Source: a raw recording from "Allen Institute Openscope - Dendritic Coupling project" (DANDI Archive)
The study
The collection was made to ask whether coupling between apical dendrites and cell bodies of cortical pyramidal neurons depends on how well visual input matches predictions. Mice were habituated to Gabor-patch sequences and natural movies, whose patterns were violated in later sessions.

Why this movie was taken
It is one recording of many, not chosen for what it shows. An awake, head-fixed female mouse (647715, Rbp4-Cre;Camk2a-tTA;Ai93, 151 days old), free to run on a wheel, views natural movies in their habitual forward direction. Layer 5 pyramidal neurons in the anteromedial visual area express GCaMP6f (brighter when calcium rises). Two planes were recorded simultaneously by two-photon mesoscope: left, nominal depth 14 µm, aimed at apical dendrites; right, 348 µm, aimed at cell bodies. Contrast is fixed, set separately per panel; a bright cell can ghost at the same spot in the other panel. Movies: 'flower' 0.8-9.8 s, 'worms' 10.8-19.8 s, 'Touch of Evil' 20.8-29.8 s, 'flower' 30.8-39.8 s and 40.8-49.8 s, with 1 s blanks between. Recorded running speed is about zero throughout. Motion-corrected and denoised by the authors; three 9.5 Hz frames averaged per frame (about 0.3 s), 160 frames, 0-50.12 s. Scale not recorded.

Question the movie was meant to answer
Does calcium signal change in either plane during the clip, where and when, and does any change relate to the movies or to the other plane?

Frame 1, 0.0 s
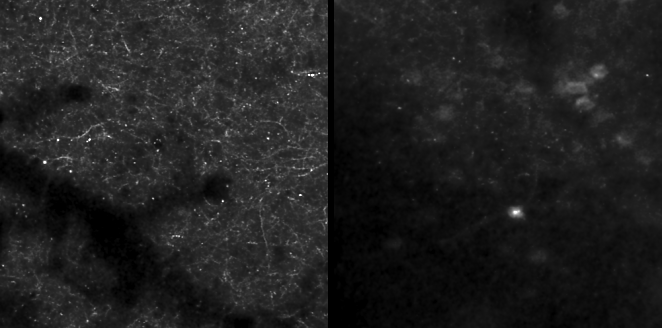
Layer 5 pyramidal neurons are filmed at two levels: their apical tufts just under the pia, and their cell bodies a few hundred micrometres deeper. Feedback from higher areas reaches tufts mainly in layer 1, while basal dendrites near the soma receive much of the local and feedforward drive. From other work, sodium spikes open voltage-gated calcium channels at the soma and can propagate back up the apical trunk, while dendritic calcium spikes can boost somatic firing. GCaMP6f reports the resulting calcium rises, and the experiment asks whether the two compartments rise together as familiar movies play.

The 'flower' movie has not started, so this frame is a pre-stimulus reference. The superficial plane holds a dense mesh of fine neurites, some beaded or punctate, interrupted by a dark, branching band that is probably a blood vessel. In the deep plane one soma far outshines a loose group of dim ones, and faint thin processes lie near it, possibly its own. It may be firing, but its bright core, where GCaMP is usually excluded from the nucleus, could equally mean heavy expression or poor health; only change over time can tell. No tuft branch can yet be assigned to any soma.

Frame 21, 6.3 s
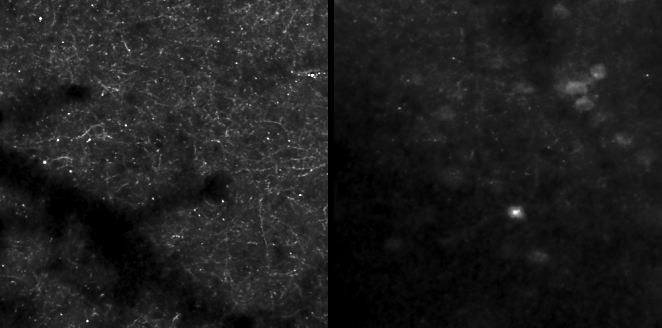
Several layer 5 neurons fire in turn, and each event reaches a different set of branches in layer 1. A long dendrite flares to about three times its resting level along its visible length at 0.6 and 0.9 s, together with several separate short segments, and all are near baseline by 2.2 s. Such synchrony suggests one neuron's tuft crossing the plane repeatedly, invaded by a backpropagating burst or a dendritic calcium spike. The flare is already full-sized in the 0.6 s frame, and 'flower' starts only at 0.8 s, so it probably began too early to be a response to the onset.

A faint, broad patch near the edge of the deep plane rises with it, possibly an out-of-focus soma. At 1.6 s one clustered soma bursts to about three times its resting level, as another group of short tuft segments lights. Near 5.0 s the cell below the brightest soma rises threefold while scattered short tuft segments flare with it, and the clustered soma brightens less strongly by 5.4 s. These are joint soma and tuft rises, but one occurrence each cannot show shared membership. The brightest soma stays constant, favouring heavy expression or poor health over firing.

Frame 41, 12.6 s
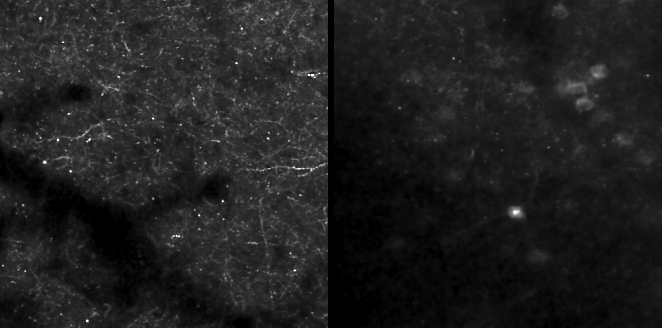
An out-of-focus layer 5 soma gives the strongest somatic event of this stretch, and layer 1 rises with it. At 6.6 to 6.9 s it climbs to over four times its resting level, while many short, widely separated tuft segments flare in the same step; both have largely faded by 8 s. The shared onset suggests one bursting neuron, though co-active cells would look similar. The same soma rises again, weakly, at 10.1 s.

The cell below the brightest soma brightens at 7.2 s and weakly at 11.0 s, and several short tuft segments light with it, some of them the ones that flared with it near 5 s.

Two long tuft dendrites fire without a clear somatic partner. The one that flared at 0.6 s repeats at 8.2 s with largely the same companion segments, which supports a single tuft; the deep patch that rose with it earlier stays dark, so that patch is probably another cell. A second dendrite, running across it, flares at 11.7 s, just after 'worms' begins, peaks at 12.0 s and has mostly faded by 12.6 s. Branch-wide calcium of this kind fits a dendritic spike or backpropagating burst better than a few active synapses. The mid-'flower' repeat shows that such events do not need a movie onset.

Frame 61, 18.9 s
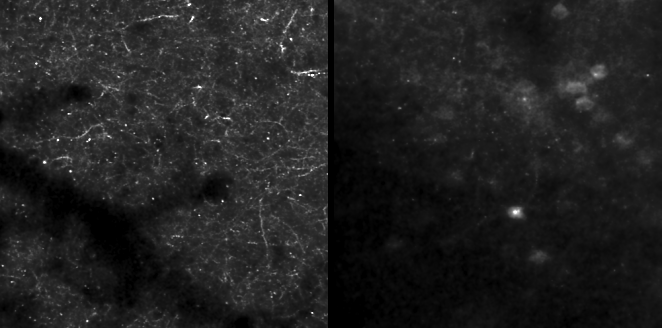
Layer 5 somata and their probable tuft branches now repeat their pairings. At 13.6 to 13.9 s the clustered soma and the cell below the brightest soma burst together, and two different groups of short tuft segments flare. They include segments that lit with the clustered soma at 1.6 s and others that lit with the lower cell near 5 s. At 18.0 s the lower cell fires without the clustered soma, and only its own group lights. Such selectivity suggests real soma-to-tuft pairs, carried in scattered segments rather than one long branch.

A soma at the far edge of the deep plane bursts twice, to about four times its resting level at 15.4 and 17.3 s, with little consistent tuft response. The long tuft dendrite from 0.6 and 8.2 s rises partly at 15.1 s and strongly at 18.3 s. It stayed dark when the lower cell fired at 13.9 s, so their closeness at 18 s is probably chance.

By 18.9 s many separate tuft segments flare, and a broad haze around a bright point appears in the deep plane. The point could be an apical trunk in cross-section and the haze a soma or basal dendrites out of focus, consistent with one neuron's burst; the haze does not copy the tuft segments, so a ghost is unlikely. All this falls within 'worms', away from its onset; the brightest soma stays constant.

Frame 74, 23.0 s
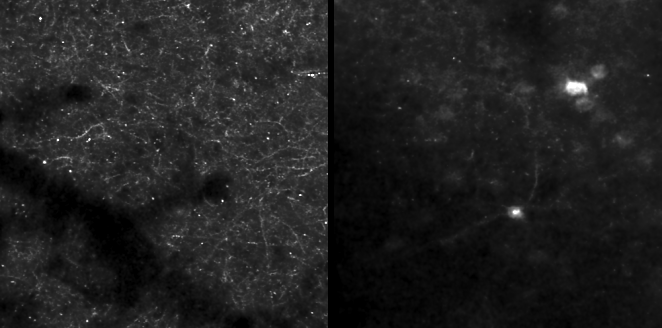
The clustered soma fires a strong burst, and its probable tuft rises with it. It is at rest at 22.4 s and reaches about four times that level at 23.0 s, while its neighbours and the lower cell stay dim, so the drive is cell-specific. No long branch lights, but the short, separate tuft segments that flared with this soma at 13.9 s all rise again by 23.0 s, whereas those paired with the lower cell stay flat. A repeated, selective match is better evidence of shared membership than a single coincidence. The burst comes about 2 s into 'Touch of Evil', whose onset brought no clear response.

The joint event of 18.9 s grows until 19.2 s in both the tuft segments and the deep haze, and both fall together, mostly gone by 19.9 s. The blurred soma that burst at 6.9 s fires again at 20.2 s, during the blank, and is nearly back to rest by 20.8 s; one tuft segment from its earlier event relights clearly and others weakly.

The brightest neuron also changes for the first time. Its soma and thin processes rise modestly together at 22.1 s; the soma settles by 23.0 s while the processes stay slightly raised. This looks like a few spikes, so the cell is not simply a constant, overfilled one.

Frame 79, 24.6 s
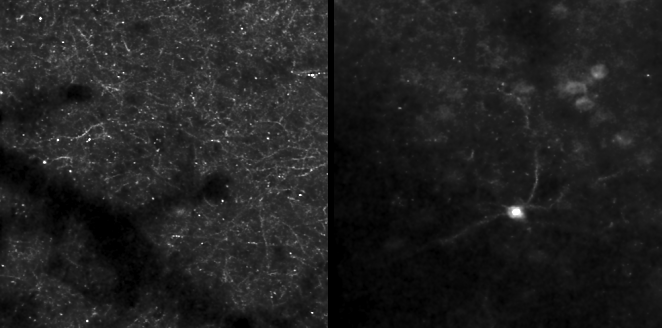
The brightest soma is now probably firing repeatedly, which makes fixed heavy expression or poor health insufficient to explain it. From 23.0 to 24.6 s its bright core enlarges, and processes leaving it on several sides, including a long one reaching toward the cluster, steadily gain calcium signal. The other two clustered somata stay about equally bright, so a focus shift is now less likely. A ramp over more than a second suggests spikes arriving faster than calcium and GCaMP6f can recover, rather than one burst. Processes running within this plane are probably basal or oblique dendrites, invaded by backpropagating spikes; slow calcium overload remains possible.

The clustered soma that burst at 23.0 s falls most of the way by 23.6 s, so its firing probably stopped abruptly.

In the tuft plane, a thin dendrite brightens only at 24.6 s, well after the soma's ramp began, giving weak evidence of coupling. All this occurs mid-'Touch of Evil', with no onset to tie it to.

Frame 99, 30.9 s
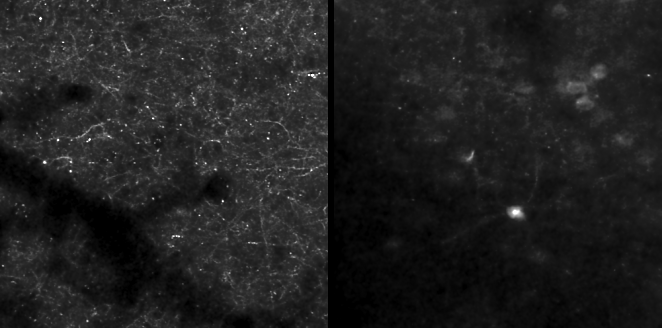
The brightest neuron's calcium ramp peaks and then largely reverses, which favours a long spike train ending over slow, irreversible calcium overload. Its dendrites peak twice, at 25.8 and 26.8 s, dim substantially by 27.7 s and then decline more slowly. The first peak coincides with a layer 1 flare: at 25.8 s a long oblique tuft dendrite and several separate segments, two of them beside the vessel, rise sharply and hold until 26.2 s. The second, equally large peak has none, so any link is inconstant; a faint superficial patch at the matching spot is probably this soma's ghost. The drop comes mid-'Touch of Evil', while the cell below brightens briefly at 27.7 s.

A new candidate for joint activity appears at 29.9 s, as that movie ends. A curved tuft dendrite flares strongly while a short hooked process in the deep plane, with a thin neurite nearby, also peaks. Their different positions argue against a ghost. They could be parts of one neuron, the hook perhaps an obliquely cut trunk, or two co-active cells. By 30.9 s the tuft has faded but the hook stays bright, with a second rise at 30.6 s that the tuft does not share. 'Flower' has just restarted without the long-dendrite flare seen at 0.6 s, though later onset responses remain possible.

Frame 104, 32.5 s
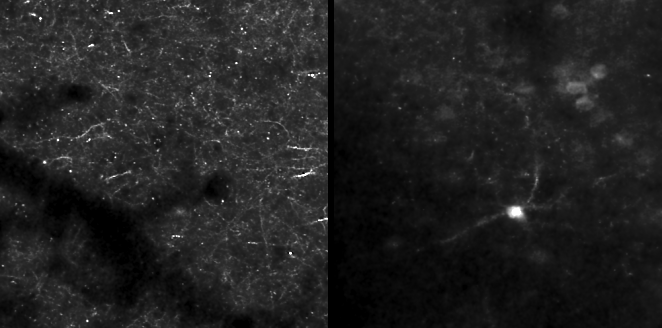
The brightest neuron fires again together with layer 1 activity, but not with the same branches as before. At 32.2 s its processes start to brighten as several separate tuft segments appear. By 32.5 s the soma, its beaded dendrites on several sides and many scattered tuft segments have risen sharply. The segments do not copy the soma's position or shape, so they are not its ghost. A high-frequency burst that invades the tuft, perhaps with a dendritic calcium spike, would explain this; averaging hides which compartment led.

The choice of branches argues for caution. The long oblique dendrite that dominated the flare at 25.8 s stays dark, and most of the segments now lit were dark then; only short pieces beside the vessel repeat. In mouse visual cortex, branches of one layer 5 tuft nearly always rise together (PMC6974354), so at least some of these segments probably belong to other cells active at the same time.

The hooked process fades mostly by 31.5 s. The burst comes about 1.5 s into the repeated 'flower'; neither this cell nor these branches rose clearly at that point in the first showing, so time-locking is unsupported.

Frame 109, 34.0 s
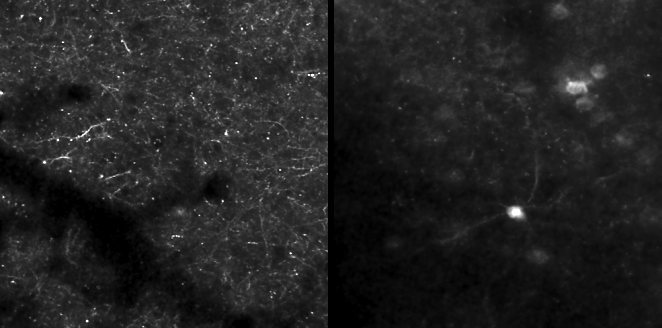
The clustered layer 5 soma starts a burst, and two separate groups of tuft branches flare in the same step. The soma is still dim at 33.7 s and much brighter by 34.0 s around a darker, probably nuclear, centre. Most of the short segments that flared with it at 13.9 and 23.0 s rise again, which strengthens the case that they are its tuft.

A branched tuft dendrite near the vessel and several other segments also rise sharply, at positions unlike the soma's, so a ghost cannot explain them. This branch stayed dark during the clustered soma's earlier bursts, so a different parent is likely. A feathery patch of out-of-focus neurites beside the brightest neuron's long process appears in the same step and is a better candidate; its soma would lie outside the deep plane. Two vessel-side pieces that lit with the brightest neuron at 25.8 and 32.5 s light now while that neuron's dendrites stay low, which weakens their link to it. The cell below the brightest soma brightens modestly.

The previous joint event decays unequally: the tuft segments largely fade by 33.1 s, while the brightest neuron's in-plane dendrites peak at 32.8 s and dim more slowly. The new rise, about 3 s into 'flower', has no clear counterpart in the first showing.

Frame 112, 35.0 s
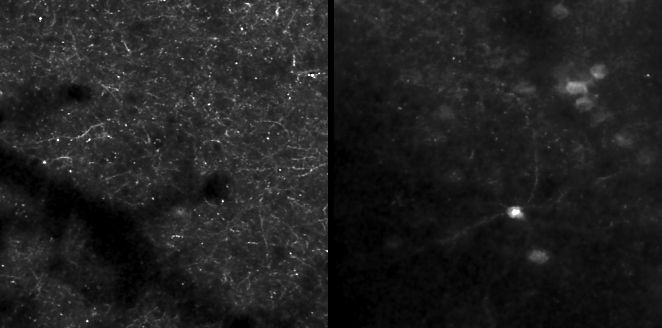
Three units that fired together now separate in time. The clustered soma's calcium peaks at 34.4 s, then falls at 34.7 and 35.0 s. The branched tuft dendrite beside the vessel peaks at 34.0 s, holds until 34.4 s and is near baseline by 35.0 s. The feathery patch around the brightest neuron's long process also peaks at 34.4 s and falls at 34.7 s. The rest of the brightest neuron does not rise, so these are probably another neuron's neurites, and they are the likeliest deep part of the cell that owns the vessel-side branch.

The lower cell peaks later, at 34.7 s, at over four times its resting level, and stays elevated at 35.0 s. Its usual scattered tuft segments begin to rise at 34.4 s, two of them brightest at 34.7 s, and mostly collapse by 35.0 s. They had also flared with it at 18.0 s, so this is again a matched soma and tuft event, with the tuft signal the briefer of the two.

Different segments far from the vessel light at 35.0 s without an obvious somatic partner. The rises come 3 to 4 s into 'flower'; the lower cell also fired about 4 s into the first showing, while the clustered soma's modest rise then came at 4.6 s, so time-locking remains weak.

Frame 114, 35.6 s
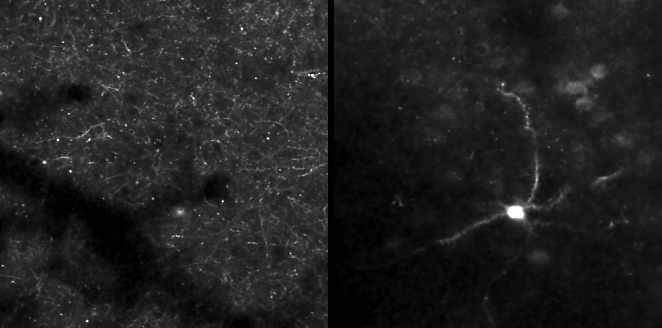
The brightest neuron probably fires another strong burst, but this time without a matching tuft flare. Calcium starts to rise at 35.3 s and climbs steeply by 35.6 s in the soma and in the dendrites around it, including the long one toward the cluster. Near and far stretches rise together within the time resolution, as expected if backpropagating spikes invade the basal or oblique arbor. Detached pieces off to one side brighten too, and are probably the same dendrites re-entering the plane.

In layer 1, only a patch at the soma's matching position brightens by 35.6 s, so it is most likely its ghost. The tuft segments lit at 35.0 s are brightest at 35.3 s, as the soma starts to rise, and have faded by the time it climbs steeply. This weakens the joint event at 32.5 s as evidence for coupling: tuft invasion may vary from burst to burst, or those segments may belong to other cells.

The lower cell falls sharply by 35.3 s and the clustered soma dims by 35.6 s, so the new drive is cell-specific. The burst comes nearly 5 s into 'flower', without a rise of this neuron in the first showing.

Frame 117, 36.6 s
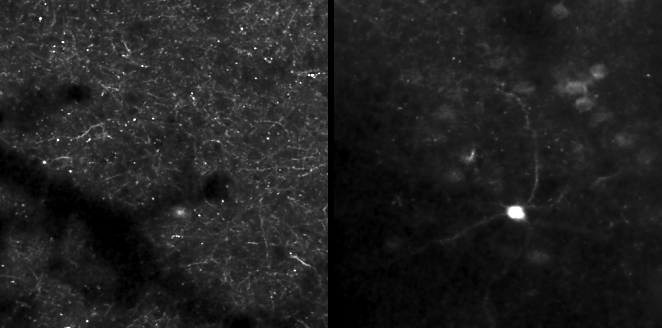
The brightest neuron's burst probably ends near 35.9 s. Its dendrites hold their high calcium until then, fall steeply together by 36.3 s and fade only a little more by 36.6 s. The soma is too close to saturation to follow directly, but its probable ghost in the tuft plane also dims after 35.9 s. No broad tuft flare came with this burst or just after it, so tuft invasion either fails on some bursts or occurs outside this plane.

A different unit fires next. By 36.6 s the short hooked process in the deep plane, active at 29.9 s, brightens nearly fourfold, with faint haze below it. In the same step a short layer 1 dendrite, far from the vessel-side branches, flares at a non-matching position, so it is not a ghost. A shared cell is doubtful: this dendrite also flared at 26.2 s without a sharp hook event, and the curved dendrite that rose with the hook at 29.9 s stays dark now. Two co-active cells are the simpler reading. The event comes nearly 6 s into 'flower', whereas the earlier one fell at the end of 'Touch of Evil', so movie locking is unsupported.

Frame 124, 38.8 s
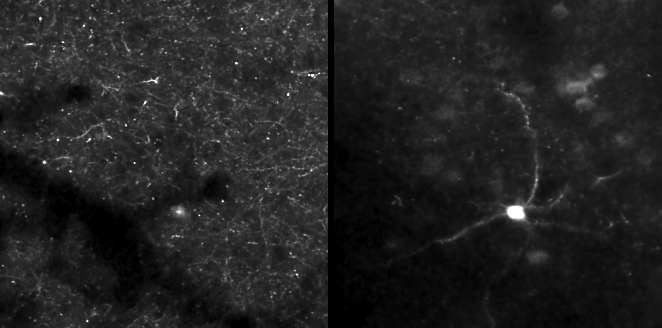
The brightest neuron probably starts another spike train, and a tuft flare appears late in it. Its dendrites are dimmest around 37.2 s, regain calcium by 38.1 s and climb steeply through 38.8 s, near and far stretches together, as expected from backpropagating spikes. Many separate layer 1 segments flare only at 38.8 s, at positions that do not match the soma, so they are not its ghost. Some are the lower cell's usual segments, and that cell brightens in the same step. The brightest of them have not flared before, not even with this neuron's earlier bursts, so they may be a third cell's tuft rather than branches recruited as firing intensified.

The lower cell also fires earlier, rising at 37.2 s and peaking at 37.5 s, and several of its usual short tuft segments rise and peak with it. This pairing now holds across repeated events.

The pairing at 36.6 s looks weaker: the layer 1 dendrite is dark by 36.9 s, while the hooked process fades over about a second, though unequal clearance could explain this.

The lower cell's 37.5 s peak falls 6.7 s into 'flower', close to its peak 6.4 s into the first showing. That hints at movie locking, but this cell is often active, so chance remains plausible; the third showing will test it.

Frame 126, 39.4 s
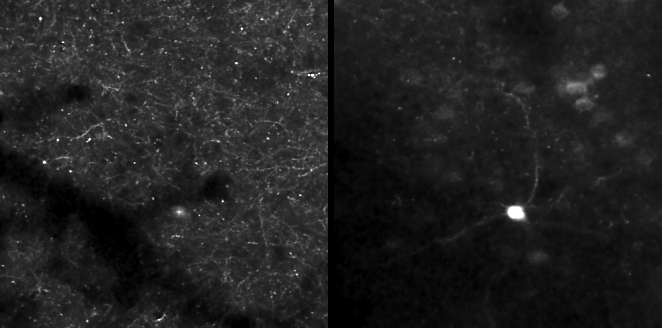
The brightest neuron's firing probably stops or slows sharply around 39.1 s. Its dendrites dim only slightly by then, and fall steeply on all sides by 39.4 s. The layer 1 segments that flared at 38.8 s are already weaker at 39.1 s and near baseline at 39.4 s, so the tuft event was brief and ended at about the same time as the somatic train or slightly before it. This overlap keeps shared membership plausible, as at 32.5 s, but the trains without tuft flares still argue against a fixed relation. The lower cell also fades by 39.4 s, so it remains a possible parent.

One clustered soma brightens briefly at 39.1 s without a new branch-wide tuft flare and is dimmer by 39.4 s. At 39.4 s a short layer 1 segment beyond the vessel lights up with no obvious somatic partner. 'Flower' is still playing, so its offset cannot explain the decline.

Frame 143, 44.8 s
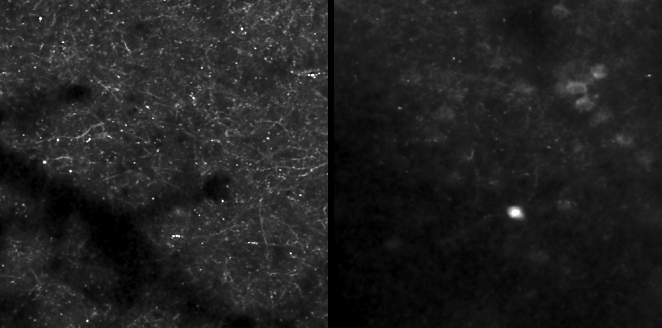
The brightest neuron probably fires one small burst as 'flower' restarts and then falls quiet. Its soma and dendrites, still dimming at 40.3 s, rise modestly together at 40.7 s, and its probable ghost rises too. That rise coincides with the onset at 40.8 s within the frame time, but none came at the two earlier onsets of this movie, so it is not a reliable onset response. From 41 to 44.8 s the dendrites lose calcium steadily, and the saturated soma core shrinks from about 42 s. The soma's decline takes seconds, longer than expected from GCaMP6f decay after one burst, so firing may taper or heavy indicator expression may slow calcium clearance. A slight focus shift could contribute, since a clustered soma now looks ring-like and a faint soma emerges beside the bright cell, but the tuft plane's landmarks stay stable.

The hooked process gradually brightens from about 42 to 44.8 s without a branch-wide tuft flare, weakening its earlier pairings. In layer 1, short segments light separately, at 41.3 and 42.9 to 43.2 s, with no clear somatic partner; a short beaded neurite brightens at 40.7 s, dims, and recovers by 44.8 s.

This showing repeats neither the long-dendrite flare at the start of the first nor the joint rises seen 1.5 and 3 s into the second, which argues against reliable movie locking.

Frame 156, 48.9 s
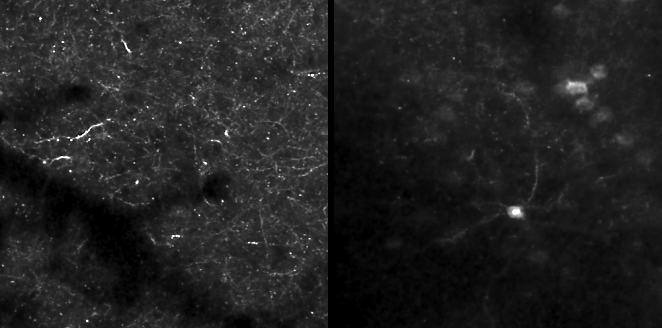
Several layer 5 neurons fire in turn, most with layer 1 segments of their own. The hooked process peaks first, at 45.7 s, more than fivefold, without a broad tuft flare, and a separate tuft dendrite flares at 46.6 s. At 47.0 s the clustered soma and the lower cell burst together, each about threefold, and both of their usual groups of short tuft segments light. At 47.6 s a soma beside the cluster, quiet until now, jumps fourfold as a few distant tuft segments flare with it. At 48.5 s the broad deep patch last seen at 0.6 s returns, with the same short tuft segment that lit then.

At 48.9 s two dendrites beside the vessel and other segments flare, as at 34.0 s. The clustered soma rises again in that step, but the vessel-side branches ignored most of its bursts, including the one at 47.0 s, so it is a poor parent for them. The brightest neuron, which regained a little calcium from 46.0 to 47.6 s, begins a clearer rise.

The lower cell's rise peaks 6.2 to 6.5 s into this showing, as it did 6.4 and 6.7 s into the others. It also fired about 7 s into 'worms' and 'Touch of Evil' and at other times, so the match is a weak hint. Tuft flares about 7 to 8 s into all three showings used different branches, which argues against a shared movie response.

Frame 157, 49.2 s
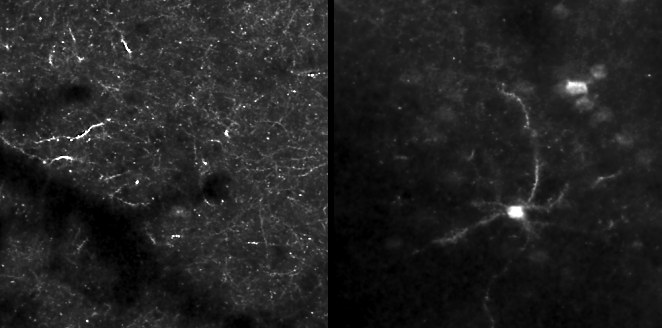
The brightest neuron now probably fires a strong burst. Between 48.9 and 49.2 s, its soma and dendrites gain calcium steeply on all sides, including the long process toward the cluster and a thin process running the opposite way, as expected if backpropagating spikes invade the arbor.

The vessel-side tuft dendrites were already bright at 48.9 s and gain only a little more, so they lead most of this neuron's rise. They were also bright at 34.0 s, when its dendrites were low, so they are unlikely to be its tuft. The clustered soma is still bright and stronger, but its usual short segments rise only weakly, so this burst may invade its tuft poorly.

Several other layer 1 segments, farther from the vessel, jump threefold only now, with the brightest neuron's burst. They flared together at 1.6 to 1.9 s, when this neuron was silent, and did not rise with its bursts at 35.6 or 38.8 s, so they are poor candidates for its tuft and probably belong to another cell. The faint superficial patch at its own position is probably its ghost.

The burst comes 8.4 s into 'flower', near its 8.0 s rise in the second showing, but it had no such rise in the first, so locking is not supported.

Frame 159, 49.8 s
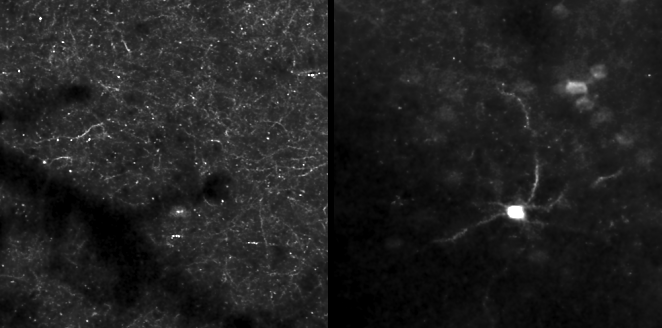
The brightest neuron's burst probably ends between 49.5 and 49.8 s, while its soma stays loaded with calcium. Its dendrites are at their highest at 49.5 s, except in the thin process opposite the long one, which is already slipping, and then dim together. The soma also peaks at 49.5 s but loses much less by 49.8 s, and its probable superficial ghost follows the same course. Thin dendrites, with more membrane per volume, usually clear calcium faster than somata, which could explain the split.

The vessel-side tuft dendrites fall sharply by 49.5 s, before this neuron's dendrites do, which again separates them from it. The clustered soma dims only slightly in that step, so it does not follow them closely either; a cell whose soma lies outside the plane remains likelier. The layer 1 segments far from the vessel, lit at 49.2 s, last until 49.5 s and are mostly gone by 49.8 s. Their course resembles the brightest neuron's here, but their flare at 1.6 s without it means that timing in one event is weak evidence.

The tuft's decline precedes the end of 'flower' at 49.8 s, so the movie's offset cannot have caused it.

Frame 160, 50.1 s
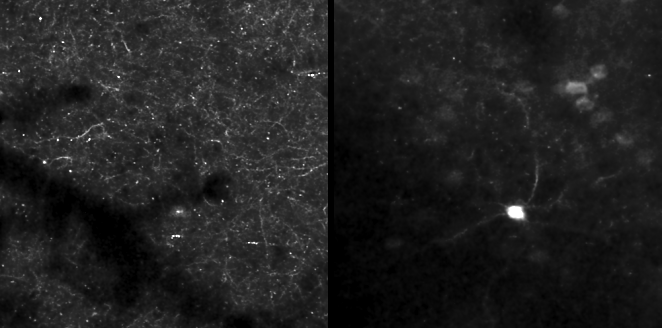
The brightest neuron's burst is over, and its dendrites are still clearing calcium. Between 49.8 and 50.1 s, they dim on all sides, including the long process toward the cluster and its beaded continuation, while the soma loses less and stays partly saturated. A detached segment to one side dims in step, supporting the idea that it is the same arbor re-entering the plane. The clustered soma keeps falling and is now about half its recent peak. No new layer 1 flare appears; the vessel-side dendrites are close to rest. Because the dendrites were already fading before 'flower' ended at 49.8 s, this is not evidence of an offset response.

Overall, calcium changes often in both planes, and soma and tuft are linked for some neurons. The lower cell and the clustered soma each rose repeatedly with their own group of scattered layer 1 segments, most fully in their larger bursts, and each group stayed quiet when only the other soma fired. For the brightest neuron no branch followed its bursts consistently. Several tuft flares had no visible soma, as expected when the parent cell body lies outside the plane. The lower cell's rise about 6.5 s into every 'flower' showing is the only hint of movie locking, and its frequent firing elsewhere leaves chance plausible.

